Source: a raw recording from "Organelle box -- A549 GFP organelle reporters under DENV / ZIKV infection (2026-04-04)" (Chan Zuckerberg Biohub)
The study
Live human lung adenocarcinoma A549 cells, each well carrying one GFP-tagged organelle marker, were imaged in 3D every 6 h on a spinning-disk confocal, uninfected or infected with Dengue or Zika virus. The collection allows organelles to be compared across these conditions over time.

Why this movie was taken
It is one of nine uninfected control fields of the RPL36 line (well C4), for comparison with Dengue (C5) and Zika (C6) wells. No virus was added here. Two grey panels show the same field. Left: GFP-tagged RPL36, a ribosome marker, as a maximum projection that may not span the cells' whole depth; it is reduced in size, gamma 0.7, and the brightest parts can saturate. Right: label-free phase reconstructed from brightfield, one plane only. Contrast is fixed across movies of this marker; bleaching, drift and focus are not corrected. Five frames at 0, 6, 12, 18 and 24 h after the first; filming began a few hours after virus was added to the infected wells. Scale 0.352 µm per pixel, each panel about 210 µm wide. Cells can move, divide or detach unseen between frames. There is one well per condition, and fields may overlap, so they are not independent replicates.

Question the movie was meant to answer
Without virus, how do the RPL36 signal's distribution and brightness, and the cells' number, shape and arrangement, compare across 24 h?

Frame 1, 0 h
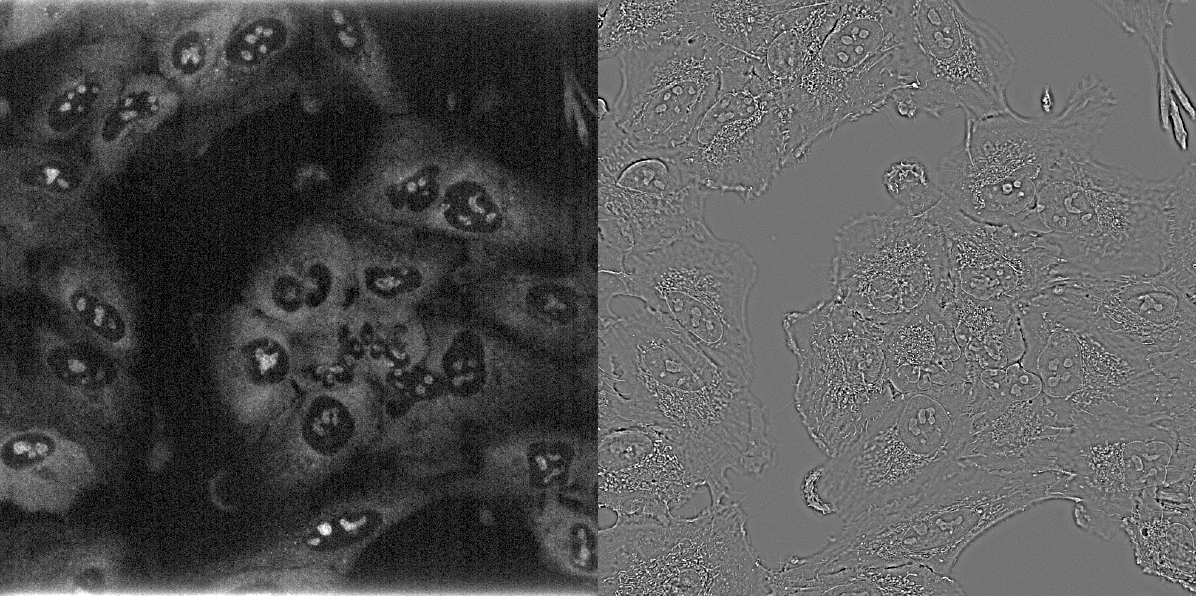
These A549 cells are building and using ribosomes, and GFP-RPL36 reports both ends of that pathway. RPL36 is a large-subunit protein: from other work, such proteins are made in the cytoplasm, imported into the nucleus and assembled onto pre-rRNA in nucleoli, after which the subunits are exported to translate. A GFP-tagged relative, RPL27, sits mainly in nucleoli and cytoplasm, with little in the nucleoplasm, where unassembled copies are degraded [PMC1885954]. The frame shows the same two pools: nucleoli are brightest, the cytoplasm carries a diffuse signal, and the nucleoplasm between them is dark. Signal varies between cells, which could reflect tag expression, ribosome content or cell thickness.

The cells form a spread but incomplete sheet, about two dozen nuclei in view, with thin lamellae bordering open substrate that takes up roughly a fifth of the field. Thick, crescent-shaped ruffles carrying some RPL36 stand on lamella edges facing the gap, probably where cells are extending or withdrawing. Phase shows the same nucleoli, often several per nucleus and irregular in shape, as expected of active tumour cells, and granular organelles crowded around the nuclei. In the central cluster some nuclei look like many small bodies; in phase these are rounded lobes grouped around compact organelle clusters, still containing RPL36-positive nucleoli. That argues against dying, shrinking nuclei; faulty or recent mitoses, or indentation by the organelles, could each produce it.

No virus is present, so the next 24 h test how far growth, division and movement alone alter this pattern, the baseline for Dengue and Zika.

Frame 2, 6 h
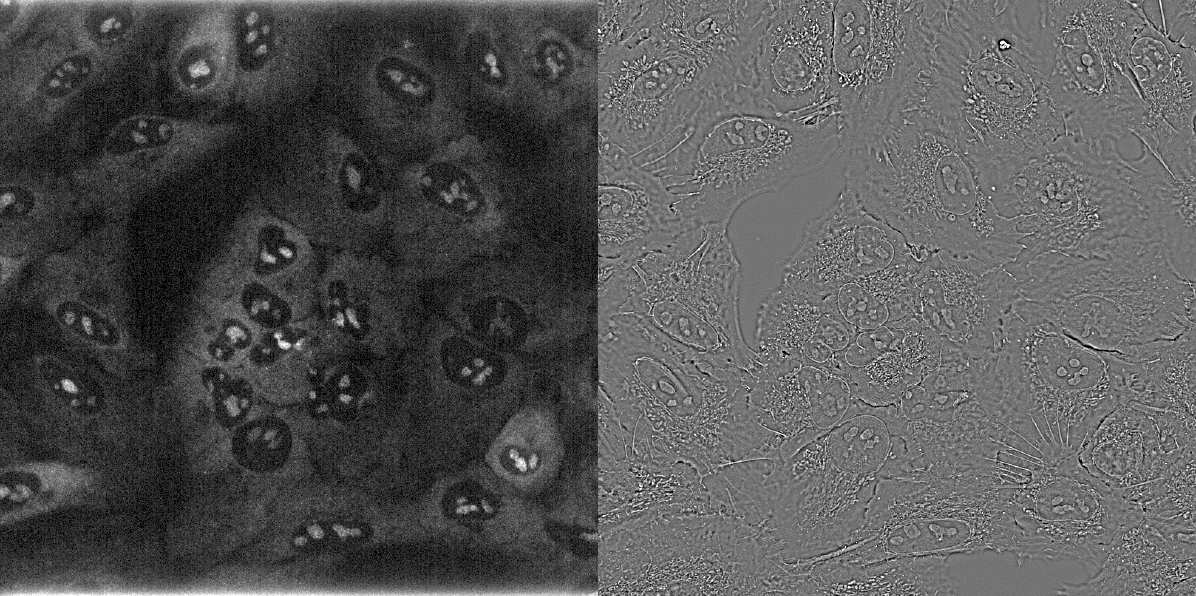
The cells are closing the open substrate by spreading and crawling while ribosome production continues. The wide gap beside the central cluster has narrowed to a wedge, and in phase thin lamellae now meet neighbours across much of the former space. Roughly 28 nuclei are in view against about 24 before, so division or entry from outside may have contributed. No mitotic figure is caught, and the 6 h gap hides the route.

Every clear nucleus keeps RPL36-positive nucleoli in dark nucleoplasm, so the two-pool pattern survives this rearrangement. Cytoplasmic signal looks dimmer and more even across the broad central cells, while a few compact cells are brighter. That favours cell thickness as one source of the variation, though bleaching or focus could contribute.

In the cluster, lobed nuclei persist, but the many small bodies have given way to fewer, larger ones. Individual nuclei cannot be traced, so this may reflect cell exchange, turning or an unseen mitosis. Their nucleoli still carry RPL36, with no sign of widespread death.

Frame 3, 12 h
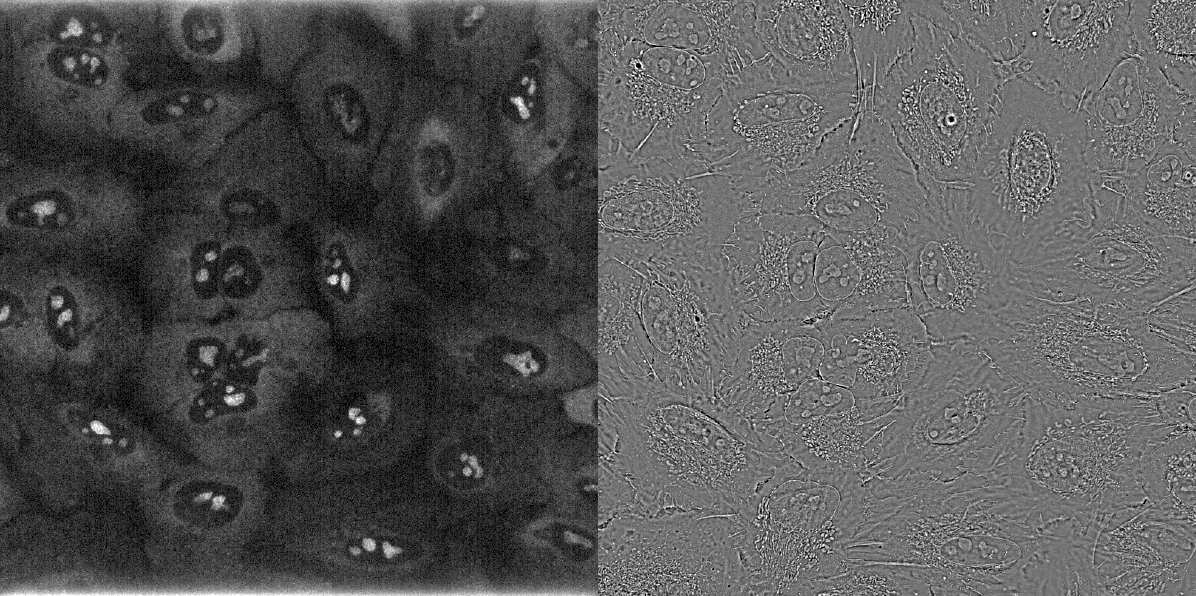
The cells have finished closing the sheet: the wedge of open substrate is gone, and in phase broad lamellae meet where it lay, thin enough that RPL36 is faint there and dark seams mark the borders between cells. About 28 nuclei are still in view, so spreading and crawling probably closed the gap more than added cells did, though balanced entry, exit and division cannot be excluded.

The crowded central nuclei have spread into smaller groups. Two lie pressed together, and a group of three below includes an irregular, lobed nucleus. RPL36 shows no seam inside either group, but phase does show dark borders where the nuclei meet, and each nucleus has its own organelle cluster on the side away from its neighbour. This favours separate cells with off-centre nuclei pushed against shared borders over multinucleate cells.

Ribosome assembly appears to continue, as most nucleoli remain bright in dark nucleoplasm. A few are dim, including in a compact, granular cell with brighter cytoplasm. Early mitosis, stress or nuclear depth could explain that cell; no mitotic figure is clear. Uninfected cells therefore already vary in nucleolar signal.

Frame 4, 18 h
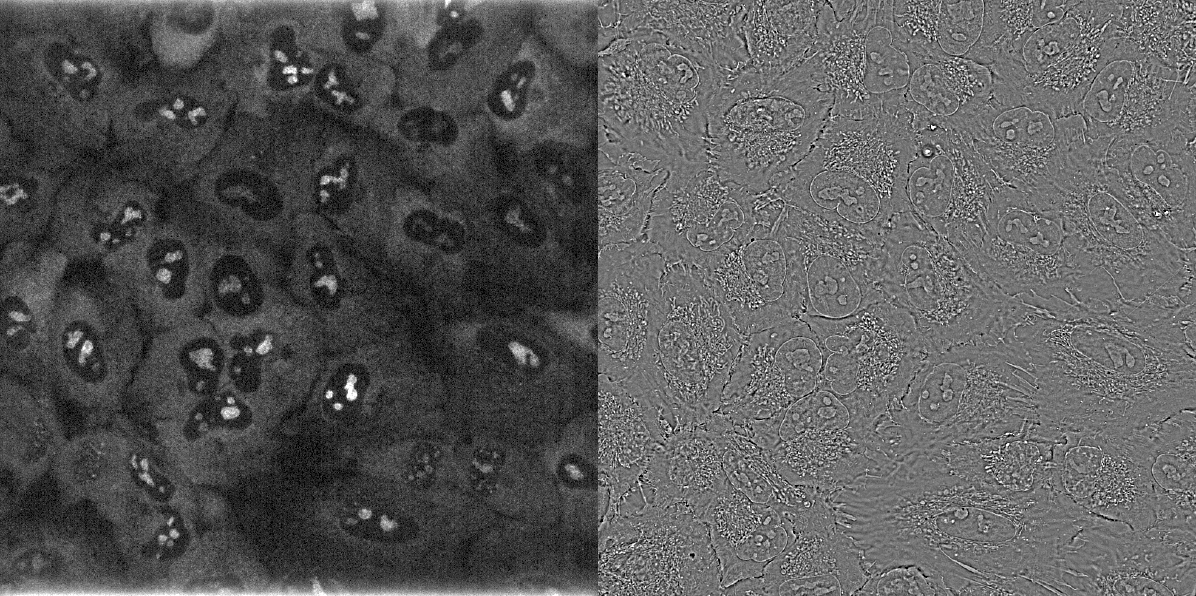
The sheet is now gaining nuclei, from about 28 to roughly 35, and division is probably part of the reason. The best evidence is two small nuclei in compact neighbouring cells that carry many scattered RPL36 spots, about half as bright as typical nucleoli, near where one nucleus with larger nucleoli lay at 12 h. In other work, pre-nucleolar bodies form on chromosomes as mitosis ends and nucleoli then reform [PMC7397901], so these are probably new sister cells. On the opposite flank of the sheet two more adjacent nuclei, about 20 µm apart, hold only faint specks in nucleoplasm that is barely darker than the cytoplasm. They may be an even younger pair, though overlying cytoplasm or nuclear depth could look similar, and no parent is visible there at 12 h. The loss of the compact granular cell also fits an unseen division, though cells may have moved in or out.

By contrast, the three central nuclei kept their positions and much of their nucleolar pattern, so they have probably not divided. RPL36 shows no seam between them, but in phase dark borders still run between the nuclei and each keeps its own organelle cluster, so three abutting cells remain the better reading. The pair above has moved apart, as separate cells can.

Most nuclei retain the two-pool RPL36 pattern. Crowding and probable division, without virus, thus come with smaller cells and some dim, dispersed nucleoli.

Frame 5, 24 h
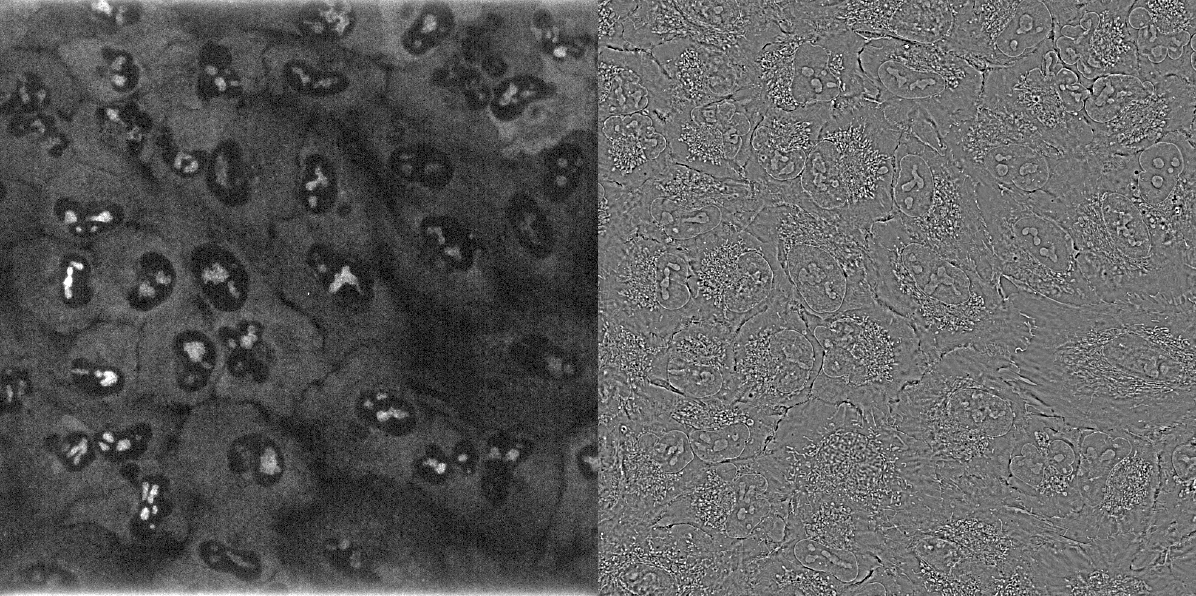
The two probable sister cells appear to have rebuilt their nucleoli. Two nuclei in nearly the same place now hold a few compact RPL36 bodies instead of many faint spots, and their signal has risen from about half that of a typical nucleolus to about the same. In other work, nucleoli gather into fewer, larger bodies after mitosis, by fusion or by clustering of the chromosome arms that carry rDNA [PMC13726607], so this supports the division reading, although no mitosis was caught. Both nuclei are lobed around a compact organelle cluster, so lobing here follows a probable division. No speckled nuclei remain at the second candidate pair's site, where neighbouring nuclei now have bright, compact nucleoli.

The sheet has grown denser, to about 40 nuclei, probably through division plus entry from outside. Several more lobed nuclei, some in adjacent pairs, now lie well away from the central group and still contain nucleoli. Of the three central nuclei, two remain side by side with a clear border between them in phase, and the third has probably moved off as the single nucleus of the broad cell below, which confirms that the remaining two are separate cells.

RPL36 stays bright in most nucleoli and diffuse in cytoplasm. Cytoplasm around the nuclei is about 30% brighter than at 0 h, probably because crowded cells are thicker, and there is no widespread death. Without virus, the main 24 h change is gap closure and crowding, while the two-pool pattern persists despite cell-to-cell variation.

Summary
A549 cells make ribosomal subunits in nucleoli and export them to the cytoplasm. GFP-RPL36 shows both pools at every time point: bright nucleoli, dark nucleoplasm and diffuse cytoplasm. This fits continuing ribosome production, though still frames measure location, not synthesis rate, and in other work part of the nuclear ribosomal protein is surplus that is degraded unassembled [PMC1885954].

At 0 h about two dozen nuclei lie in an incomplete sheet, with roughly 20% of the field open substrate. By 6 h the cells have spread and about 4% is open, mainly a wedge, and by 12 h none is. Nuclei number about 28 at both times, so spreading and crawling probably did most of the closing. Counts then rise to about 35 at 18 h and 40 at 24 h, probably through division plus entry. The best division evidence is a pair of nuclei with scattered RPL36 spots at 18 h and compact nucleoli at 24 h; a second, fainter pair at 18 h is a weaker candidate. No mitosis was caught. Lobed nuclei occur throughout and keep their nucleoli. The sheet shows no widespread death.

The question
The movie answers this partly. Distribution is clear: all five frames show the same two-pool pattern, despite variable nucleolar number, shape and brightness. Arrangement is also clear: open substrate at 0 h, a wedge at 6 h, a closed sheet at 12 h and crowding at 18–24 h, with broad lamellae giving way to more compact cells in many places. Cell number rises; the closely packed central nuclei look like separate abutting cells, but division cannot be separated from migration. Brightness is least certain in its cause. Cytoplasm around the nuclei reads slightly lower at 6–12 h (by up to about 8%), then about 30% above the start at 24 h, and typical nucleoli are about a quarter brighter. Net bleaching therefore does not dominate, but thickness, focus and real ribosome content are confounded. Across the cell-covered area, one other uninfected field of this well brightened similarly and another hardly did, so one field cannot establish a control average.

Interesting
1. Lobed nuclei appear from 0 h, often in adjacent cells and wrapped around a compact organelle cluster, with RPL36-positive nucleoli. They also occur in two other uninfected fields at 24 h, so they are not a sign of infection. The probable sister nuclei are lobed at 24 h, so lobing may follow division, through segregation errors, nuclear reassembly or indentation by the organelles. The shapes are clear; the origin is uncertain. Lamin and centrosome labels, with imaging every few minutes, would test this.

2. The sister pair's scattered spots become a few compact bodies within 6 h, consistent with nucleolar reassembly after mitosis. I am moderately confident; transient stress or cell exchange could look similar. A DNA or cell-cycle reporter plus a fibrillarin or nucleophosmin marker would distinguish these.

3. A very broad cell at the field's margin seems to stay spread from 12 to 24 h while the rest crowds. Its nucleolar signal falls by more than half between 18 and 24 h while its nearby cytoplasm is unchanged. It may be arrested or senescent-like, with falling ribosome assembly. Confidence is low, since nuclear depth or changed identity could explain it. Tracking, full-depth stacks, EdU and nascent-rRNA labelling would test it.

